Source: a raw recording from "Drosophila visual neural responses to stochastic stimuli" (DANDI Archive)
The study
The authors alter ion channel expression in single cell types of the living fly's motion-detection circuit and ask how the timing of inputs to the direction-selective T4 (light edges) and T5 (dark edges) neurons sets speed tuning.

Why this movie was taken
It is one of many recordings collected to compare manipulated flies with controls. By its label, this female is a genetic control (Mi1 driver, no manipulation). T4 and T5 in the optic lobe carry GCaMP6f, brighter when calcium rises, imaged by two-photon microscopy. Left: fluorescence, fixed contrast. Right: dF/F against each pixel's 25th percentile in the clip, black -78.3% to white +423.4%, dim pixels damped. Clip 0 to 59.69 s, 195 frames, about 0.31 s apart, each averaging 4 raw frames (first 780 of 12762; 13 Hz assumed, though one header says 3 Hz). Visual stimuli were used, but their content and times here are not stored. Scale and orientation unknown; regions are unlabelled. Stored frames appear motion-corrected; 166 raw frames were moved back, so jumps and black margins may be artefacts. Stripes or uniform flicker are probably stray stimulus light. The clip was not chosen for its content and may be uneventful.

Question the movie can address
Does fluorescence change during this minute, and if so where, when and for how long?

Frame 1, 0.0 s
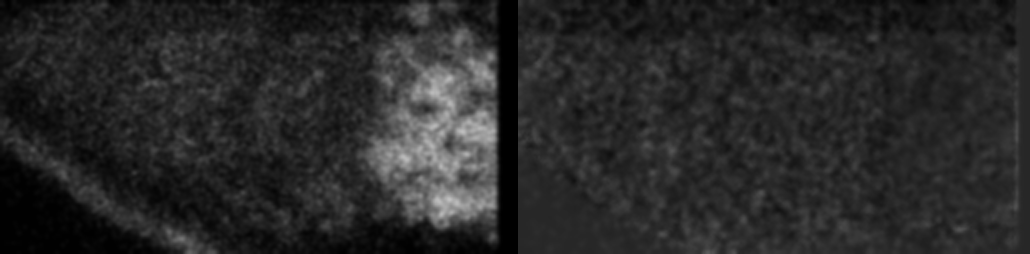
T4 and T5 neurons are the first cells in the fly's motion pathway to be strongly direction selective. T4 dendrites in the medulla compare inputs from neighbouring points in visual space, with Mi1 providing a major excitatory input for light edges; T5 does the same for dark edges in the lobula. Both send axons to the lobula plate, where four layers each represent one direction. From other work, the relative timing of fast and delayed inputs sets the speed each cell prefers, which is why the study alters channels in single input types. This female carries the Mi1 driver without manipulation, so her circuit should show normal timing.

GCaMP6f fluorescence is concentrated in one dense mass of rounded, cell-sized profiles beside a broad, much dimmer territory. The mass is probably packed T4/T5 cell bodies, which lie in the cortex of the lobula plate (PMC4496578), with unlabelled nuclei or gaps between them. The dim territory is probably neuropil filled with fine T4/T5 processes. The thin oblique band beyond it is brighter than the territory and set apart by a darker gap, so it is probably another labelled layer. T4 and T5 share the lobula plate strata, but T4 dendrites occupy only medulla stratum M10 and T5 dendrites only lobula stratum Lo1 (PMC4496578); this frame cannot name either neuropil.

Calcium is near baseline: dF/F is close to zero throughout, with only fine grain that looks like photon noise. The bright mass therefore reflects abundant indicator or resting calcium, not a response. Whether a stimulus is on is unknown.

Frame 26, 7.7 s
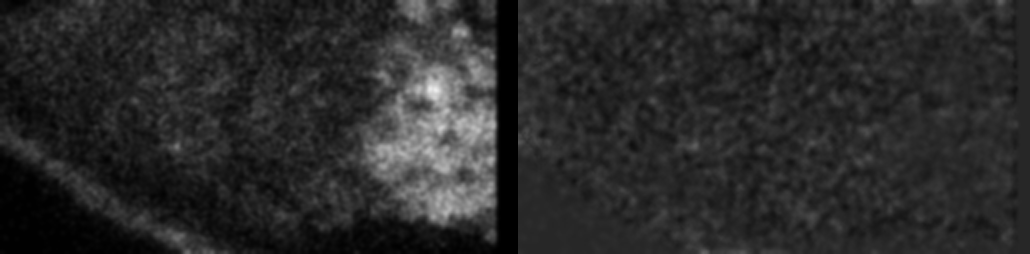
A few T4/T5 neurites are briefly active just after the clip opens, and then the population settles to rest. From 0.3 s to about 1.5 s one spot in the dim territory stands at about twice its later level, and the band's end nearer the dense mass is more than doubled in dF/F. Both fade over one to two seconds. The mass keeps its place and pattern meanwhile, so a real calcium response is likelier than movement. It may be the tail of an earlier stimulus or a reaction to one starting, but nothing here shows which.

From about 3 to 7.7 s the dim territory and band stay within the grain, and no synchronous volley crosses T4/T5.

In the mass, the centre of one rounded profile brightens by roughly a sixth over these seven seconds and becomes a compact bright spot from about 5 s. A slow calcium rise in one cell body could do this, but GCaMP6f usually reports visual responses as faster transients. Slow tissue drift bringing a brighter part of the cell into focus is at least as likely, because dF/F rises only slightly.

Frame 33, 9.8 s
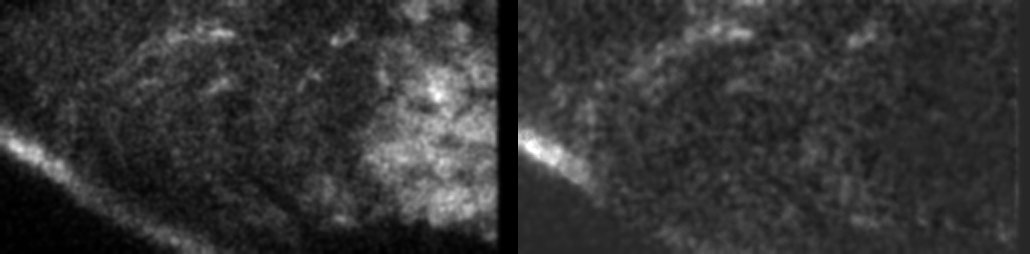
Calcium rises in T4/T5 neurites, the first strong activity in this clip. Faint dF/F signals appear in the dim territory and its bordering band by about 8.6 s. By 9.2 to 9.5 s, curved strands and small patches stand out, probably active dendrites or axon terminals in layered neuropil; which neuropil remains unclear. Some are already weaker at 9.8 s.

The band responds most strongly. Its peak starts partway along at about twice baseline, then shifts steadily away from the dense mass and reaches about four times baseline at the far end by 9.8 s. In retinotopic neuropil, a moving edge would recruit neighbouring columns in this order.

Light collected from outside the tissue roughly doubles over the same interval. It is probably stray light from the stimulus screen, so the screen is probably growing brighter and the edge, if there is one, is probably a light edge. A uniform leak cannot make local strands, and the dense mass stays near zero dF/F with its pattern unchanged, so neither stray light nor focus change explains the response. The mass's near silence suits cell bodies, where fly neurons often show weak calcium signals.

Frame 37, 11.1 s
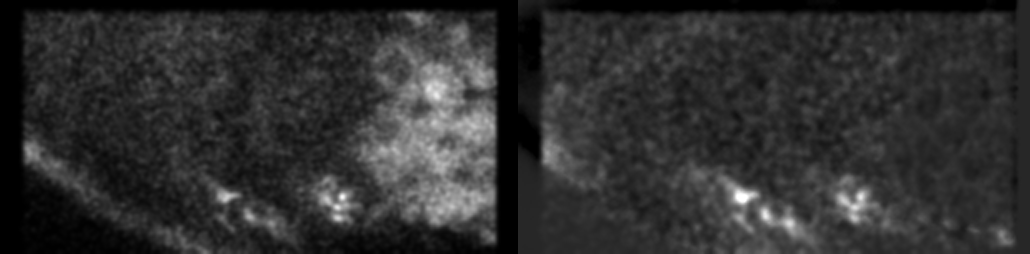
T4/T5 activity is passing from one group of neurites to another rather than spreading through the whole population. The band's active end stays bright to 10.5 s, and the stretch beside it falls by half by 10.8 s. A shift of the tissue then carries the most active end out of view, so its own decline cannot be followed. In the curved strand, the remaining signal moves toward the band by 10.5 s, then disappears. A decline over about a second fits calcium being cleared after a brief response, combined with GCaMP6f's own decay.

Meanwhile, two new groups light up between the band and the dense mass: a beaded row and a rounded cluster, probably clumps of dendrites or axon terminals. Both are faint at 10.5 s and clear by 10.8 s; at 11.1 s the row's peak has moved away from the dense mass. This staggered order suits a stimulus crossing a retinotopic map, but neurons tuned to different stimuli could also take turns. Light from outside the tissue is still climbing, which favours a stimulus in progress.

A large motion correction at 10.8 s leaves focus change possible. However, the faint earlier signals, growth after the shift and unchanged dense mass favour real calcium rises.

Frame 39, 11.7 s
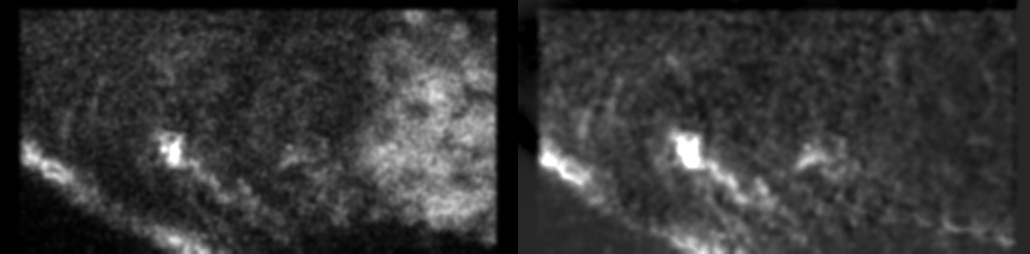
T4/T5 activity is travelling along the beaded row away from the dense mass, probably handed from one set of neurites to the next. The beads give way to a continuous zigzag strand by 11.4 s; by 11.7 s its far end is an intensely active patch while the stretch behind it dims. The rounded cluster changes in parallel: it fades by 11.4 s, then signal appears on its side toward the row.

Two groups shifting the same way strengthens the case for a moving stimulus crossing a retinotopic map. T4/T5 arbors span only a few columns, so recruitment of successive cells is likelier than calcium spreading within one neuron.

The band's end responds again, rising from 11.1 to 11.7 s, and a more distant stretch joins it. The same neurites can thus be re-excited within about two seconds, perhaps by another edge. The dense mass stays flat, so focus change alone is unlikely.

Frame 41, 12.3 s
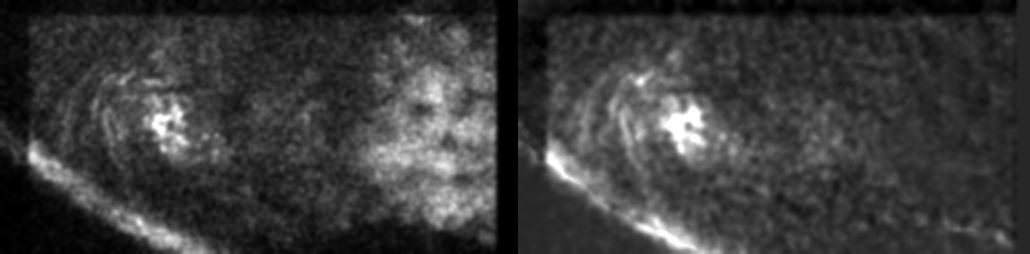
T4/T5 activity now covers more neurites, and its focus keeps advancing across the dim territory, away from the tissue margin. The patch at the end of the zigzag strand widens at 12.0 s while the strand fades, then opens by 12.3 s into lobes around a dark gap, more than half a patch-width farther on than at 11.7 s. Neighbouring arbors probably join while the first ones decline. Thin nested arcs beyond it brighten together. They probably mark parallel layers or bundles of T4/T5 processes, perhaps lobula plate strata, though the frames cannot name the neuropil.

The rounded cluster briefly becomes a diffuse ring at 12.0 s and is almost gone at 12.3 s. Calcium stays high in the band, where the stretch nearer the dense mass more than doubles its response and the two active stretches merge, so excitation there is now broad rather than local.

The dense mass holds nearly the same place and pattern through these frames, so displacement does not account for the advance, although a small change of plane could still alter which arcs are seen. Light from outside the tissue is now about three times its resting level, as expected if the screen is still brightening.

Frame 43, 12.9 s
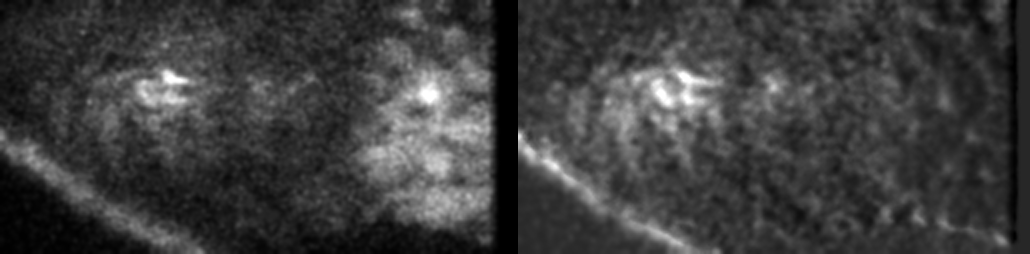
Calcium in the active T4/T5 neurites is now falling, although its focus is still moving on across the dim territory. At 12.6 s the lobed patch splits into narrow branches, with a fine process trailing from it; by 12.9 s a small forked group around a dark centre, farther from the band again, is the brightest part. This continues the advance from the beaded row, as successive retinotopic cells would when a moving edge passes. The nested arcs fade into diffuse streaks and the band loses about a third of its signal while staying well above baseline, a partial decline that fits calcium clearance plus GCaMP6f decay. A weak cluster toward the dense mass appears only at 12.9 s and may not be a response.

The tissue drifts sideways a little by 12.9 s, but by much less than the focus of activity travels and in a different direction. A compact spot in the dense mass brightens at the same time, and fine outlines appear in the mass's dF/F. The drift explains the outlines, and a small change of plane or slow calcium in one cell body could explain the spot. Movement therefore blurs details of the pattern without replacing the calcium signal.

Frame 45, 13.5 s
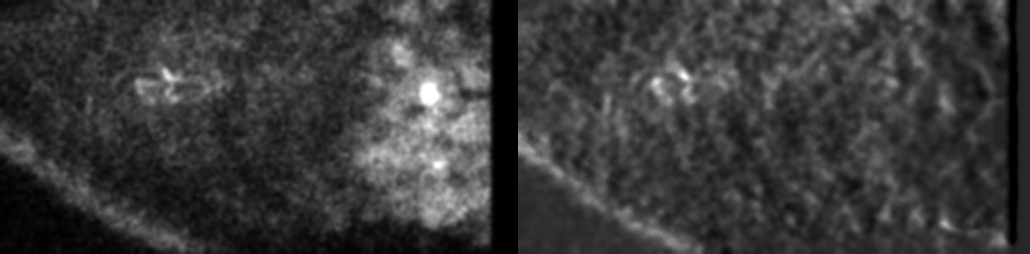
Calcium keeps draining from the T4/T5 neurites, and the advance across the territory ends at the forked group. That group fades almost in place around the same dark centre, from several-fold above baseline at 12.9 s to a few moderate spots and thin outlines by 13.5 s. Fading in place over about half a second fits calcium clearance plus GCaMP6f decay better than further travelling excitation. The band also falls but stays raised, and the diffuse streaks nearly disappear. The weak cluster toward the dense mass is still there at 13.2 s before dimming, so a small response is now more plausible.

Light from outside the tissue has reached about three times its resting level and stays there as the neurites quieten. Its rise is probably the screen becoming bright during the bout, so the cells seem to respond to the change more than to the new brightness itself.

The compact spot in the dense mass brightens as the neurites decline, with an apparent dF/F rise. One cell body could be gaining calcium, but the mottling around it rearranges and fine edges appear along the tissue margin, so a focus shift is probably the larger cause. The same shift may sharpen the fading neurites into outlines.

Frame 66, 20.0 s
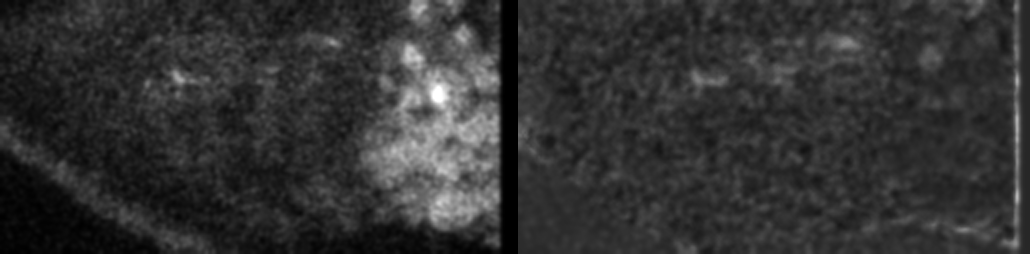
Most T4/T5 neurites return to rest, but one small group keeps its calcium raised. The band is near baseline by 15.7 s, while the forked neurites stay moderately bright and shrink to a short remnant by 20.0 s. More than six seconds outlasts GCaMP6f decay after a brief response, so these cells are probably still being driven, unless a strongly labelled process simply remains in focus. Light from outside the tissue stays at about three times its resting level throughout, so the screen is probably steadily bright, and a sustained light could supply that drive.

Weaker responses recruit other neurites. A small group beyond the arcs rises near 17 s and is gone by 18 s. Signal toward the dense mass is faint at 17.8 s; by 19.1 s a chain of patches leads from the forked group to a thin streak, and it is weaker at 20.0 s. The dense mass keeps nearly the same pattern, so a focus shift is a less likely cause here.

The compact spot stays bright with little dF/F, supporting a strongly labelled profile rather than a response. Two rounded, cell-sized profiles nearby show slight, lasting dF/F rises, possibly slow somatic calcium or a settled plane.

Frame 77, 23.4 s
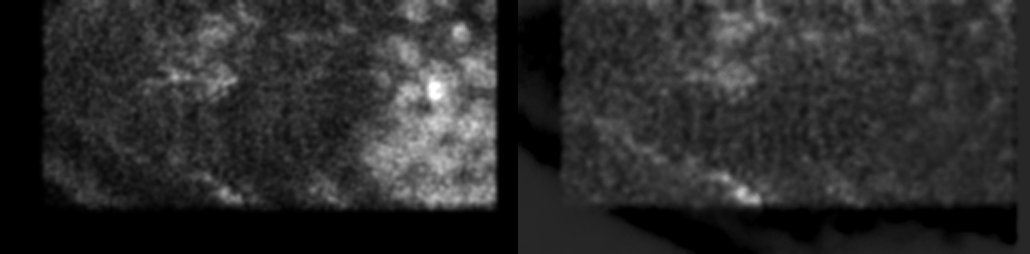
A second broad bout of T4/T5 activity begins just as the prolonged response finally ends. The forked remnant and the thin streak fade by 21.2 s, so drive to those neurites has probably stopped, after which calcium clears. Diffuse dF/F then rises nearby by 21.5 s and resolves by 22.2 s into a compact, cross-shaped cluster and beaded processes toward the dense mass. By 23.4 s the cluster has softened, with patches beside it still raised.

Another group becomes active later: a small, intense spot at the tissue margin beside the mass at 22.8 s, then by 23.4 s a strand running parallel to the band, brightest at its end nearer the mass. Activity is again moving away from the mass, starting where the first bout's rounded cluster lay. The visible part of the band stays dim, so this is probably a separate layer of T4/T5 processes.

Light from outside the tissue begins to fall near 21 s and is still falling, so the screen is probably darkening, and a dark edge is the likely drive. Large motion corrections accompany the bout, as they did the first, so plane changes may shape these patterns. The diffuse rise precedes the large displacement, however, and the visible dense mass changes little, favouring real calcium entry.

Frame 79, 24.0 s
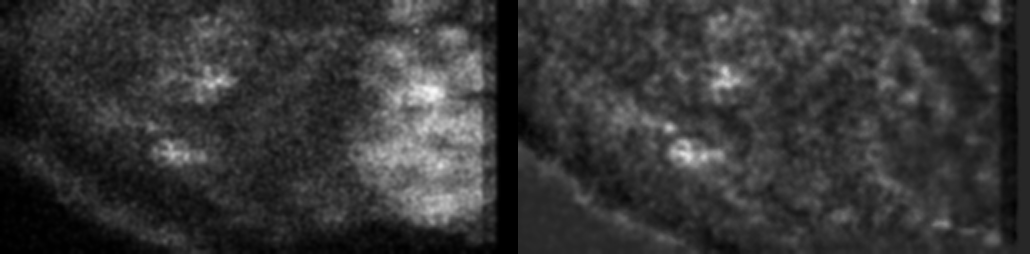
T4/T5 activity passes along the strand beside the band, away from the dense mass. At 23.4 s the calcium peak sits at the strand end nearer the mass. By 23.7 s that end has faded to a weak tail and a compact patch farther along is bright; by 24.0 s the patch has become a small ring with a short tail, and a spot beyond it is raised. The dense mass hardly moves from 23.4 to 23.7 s, so this early jump is not simple sideways displacement. Successive cells in a retinotopic row would explain it. The row is the one the first bout followed, in the same order, but now while the screen is probably darkening. A dark edge following the path of the earlier light edge is therefore a good explanation.

The cross-shaped cluster sharpens again at 24.0 s, suggesting sustained or renewed drive. That frame is smeared, however, with mottling stretched and new outlines in the dense mass's dF/F, so movement probably accounts for those outlines and may alter the cluster's shape. The whole length of the band is back in view and stays quiet, unlike in the first bout.

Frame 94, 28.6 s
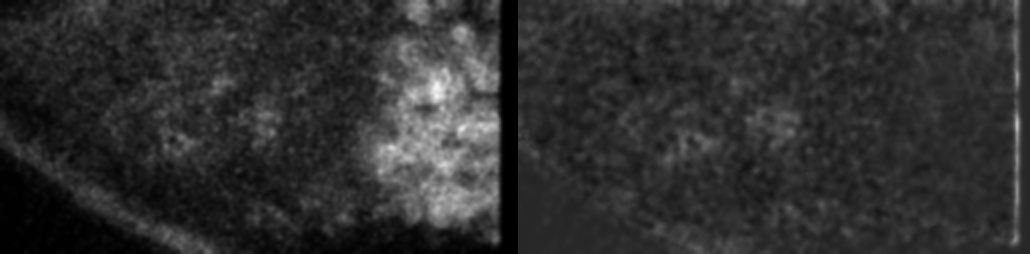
The second T4/T5 bout peaks and then collapses, leaving only weak, scattered calcium signals. Activity continues past the ringed patch: by 24.3 and 24.6 s a compact group between the strand and the cross-shaped cluster is intensely bright, farther along the path the first bout took, while the cluster itself broadens. The dense mass stays within a small fraction of that distance, so the group is probably the next set of retinotopic neighbours. Both have lost most of their signal by 25.5 s, about the pace expected from GCaMP6f decay once excitation stops. Light from outside the tissue returns to its low resting level by about 27 s, as if the dark edge has finished crossing and left the screen dark.

Small groups then take turns. Paired spots near the former cluster and a patch toward the dense mass appear by 26.5 s; the spots fade while the patch lasts to 27.7 s, joined by a weak group near the earlier ring. Both are faint by 28.6 s. These cells probably receive brief or weak drive, perhaps from the steady dark screen, though continuing shifts may bring some processes in and out of focus. The dense mass and band show no comparable dF/F response.

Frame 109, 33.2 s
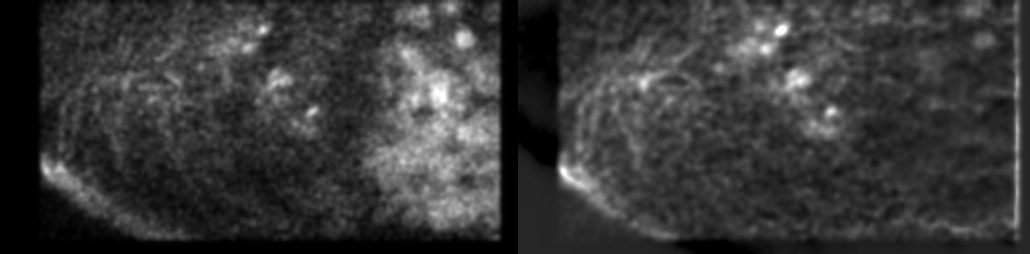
T4/T5 neurites come to rest, then enter a third bout of activity. Residual patches fade to near-baseline dF/F by 31.7 s. Calcium rises first in the band, by 32.0 to 32.3 s, and by 32.6 s also in a compact cluster across the dim territory and a faint strand, while the dense mass keeps its place and pattern. This start is therefore hard to blame on movement.

By 33.2 s that cluster persists, two more clusters lie in a row toward the dense mass, and the band's peak has slid away from the mass while growing to more than three times baseline, as it did when the first bout began. Several retinotopic groups are probably being driven together.

Light from outside the tissue, low since about 27 s, triples again by 33.2 s. Like the first bout and unlike the second, this one comes as the screen probably brightens, so a light edge is the likely drive and the band probably belongs to cells that prefer light edges.

The nested arcs return as a large motion correction occurs, and fine outlines appear across the dense mass's dF/F, so a focus change probably adds to this pattern. The same shift may explain the brighter rounded profile in the mass. The fly may also move when the stimulus comes.

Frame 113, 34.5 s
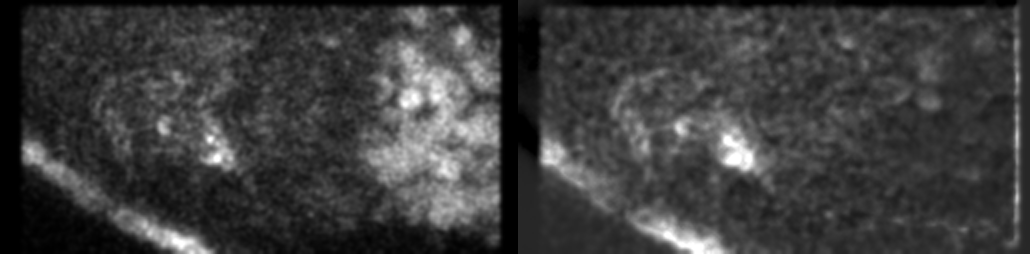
The third bout of T4/T5 activity passes from many neurites to one main group and a new part of the band. At 33.5 s the row of clusters stretches into beaded strands, then fades. A compact patch lights up beside a strand by 33.8 s and stays intense to 34.5 s, broadening into lobes as its peak moves toward the band. The strand dims in place from 33.8 to 34.2 s, so sideways tissue movement alone cannot explain the patch's early advance. Neighbouring retinotopic cells taking over from one another probably can.

The band's calcium peak also shifts from the end farther from the dense mass to a stretch nearer it, clear at 34.2 s and several-fold above baseline at 34.5 s.

By 34.5 s, however, the arcs have tightened, the image has shifted and the mass's compact spot has returned, so a change of plane through curved neuropil probably shapes the last steps. Two rounded profiles in the mass rise only weakly in dF/F, which may also be refocusing.

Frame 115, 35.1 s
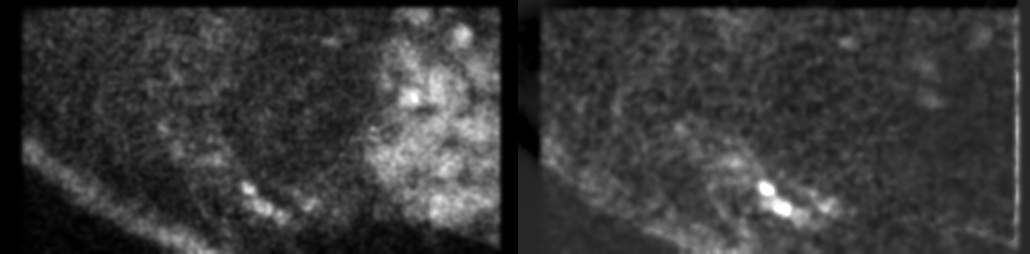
T4/T5 activity passes along a row of neurites toward the dense mass, opposite to the travel away from it in the first two bouts. At 34.8 s the lobed patch narrows while calcium rises in a strand leading from it; by 35.1 s the patch is only faintly raised, two compact beads farther along are several-fold above baseline, and a weaker group is active beyond them. The beads are probably clustered arbors of neighbouring retinotopic cells. A stimulus moving the other way could reverse the order, but so could unrelated local inputs.

The band falls from strongly active to only slightly raised, and the arcs nearly vanish. Loss of drive with GCaMP6f decay could explain this, though it is fast enough that a focus change may help.

The tissue is displaced and blurred at 34.8 s, so that step is uncertain. By 35.1 s the mass has largely regained its 34.5 s position and pattern, so sideways displacement alone cannot explain the patch-to-beads handover.

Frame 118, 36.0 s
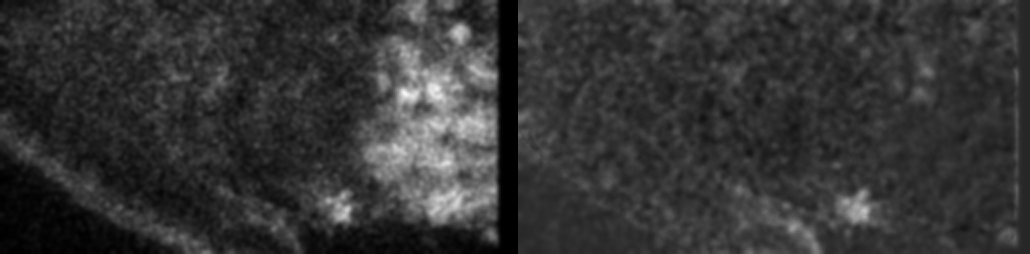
Calcium activity in T4/T5 continues its advance toward the dense mass and settles in one group of neurites beside it. The two beads lose most of their signal and merge into a weaker strand by 35.4 s, while the group beyond them extends toward the mass. By 35.7 s that group has become a star-shaped cluster, probably clumped dendrites or axon terminals, and it stays moderately raised in place to 36.0 s. The star sits where the first bout's rounded cluster lay. There it lit up early and the central patch followed; here the patch led and the star is last, so the first bout's route is being run in reverse. An edge crossing the same retinotopic cells in the opposite direction is the simplest explanation.

The strand behind fades more slowly, its stretch at the tissue margin lasting longest, and the band returns close to baseline, so the third bout is narrowing. Light from outside the tissue has levelled off at about three times rest, so the screen has probably become fully bright.

The band and mass keep nearly the same position, so sideways displacement cannot account for the handover. The beads drop quickly even for GCaMP6f, however, and the mass's mottling changes slightly, so a focus shift may hasten their loss.

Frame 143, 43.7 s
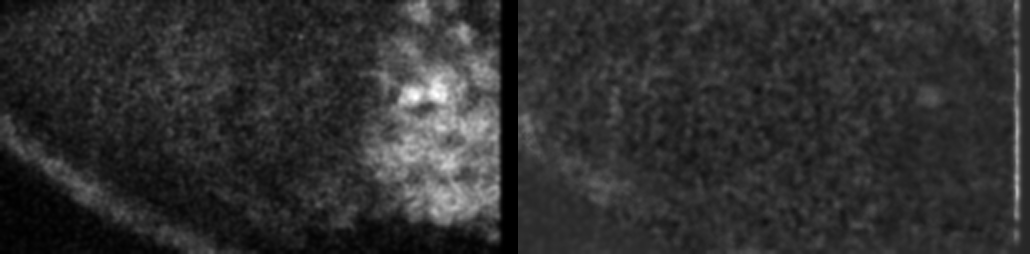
T4/T5 activity jumps to a separate set of neurites and then dies away, ending the third bout. By 37.2 s the star-shaped cluster and the strand behind it are near baseline. Calcium is instead raised across the dim territory, away from the tissue margin: a branched strand leads through a diffuse patch to two compact, intense spots beside the dense mass. Two spots there were already visible at 36.3 s. These are nearly the same neurites as the chain of 18 to 20 s, and both times the screen had probably been bright for a few seconds, so these cells may respond late to sustained light. Only a faint strand remains at 38.5 s, consistent with loss of drive followed by GCaMP6f decay.

From 40.0 to 43.7 s the territory stays mostly at rest, but the band's far end is raised again, about two and a half times baseline from 41.2 to 42.8 s, with weaker signal along the rest of it. Light from outside the tissue remains high and steady, so this is probably tonic or local drive rather than a new edge.

The mass's compact spot returns by 38.5 s and gains a bright neighbour by 40.0 s, with little dF/F, so the plane probably moved slightly. The later rest is more secure, because the mass then holds nearly the same pattern.

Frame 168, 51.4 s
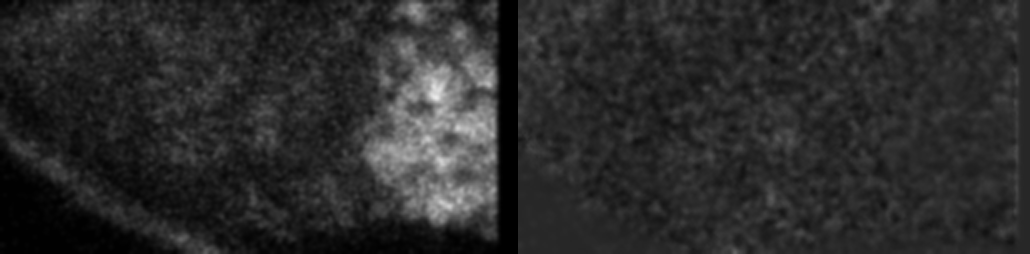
T4/T5 neurites leave rest for a fourth bout of calcium activity, which crosses the dim territory toward the tissue margin. After near-baseline dF/F at 45.2 s, two branched clusters are intensely active at 45.5 s and three by 45.8 s. The peak then steps toward the margin through 46.2 and 46.8 s while the clusters behind it fade, and by 47.4 s it is a small spot at the margin. A thin strand parallel to the band is also raised. This broadly follows the third bout's route, in the same direction, as successive retinotopic cells would under another edge. Two small groups at the opposite edge of view then rise and fade between about 48.6 and 51 s, and the population is quiet by 51.4 s.

Light from outside the tissue falls from about 44 s to its low level by 49 s, so the screen is probably darkening and a dark edge the likely drive. The band stays near baseline, as in the second bout, which also came with falling light.

The image is displaced at 45.5 to 46.8 s, but similarly at 48.9 s, when the central neurites are nearly silent, and the mass keeps its pattern. Displacement alone therefore cannot create the travelling clusters.

Bouts begin every 11 to 13 s, alternating between rising and falling light, which makes a repeated stimulus their probable cause.

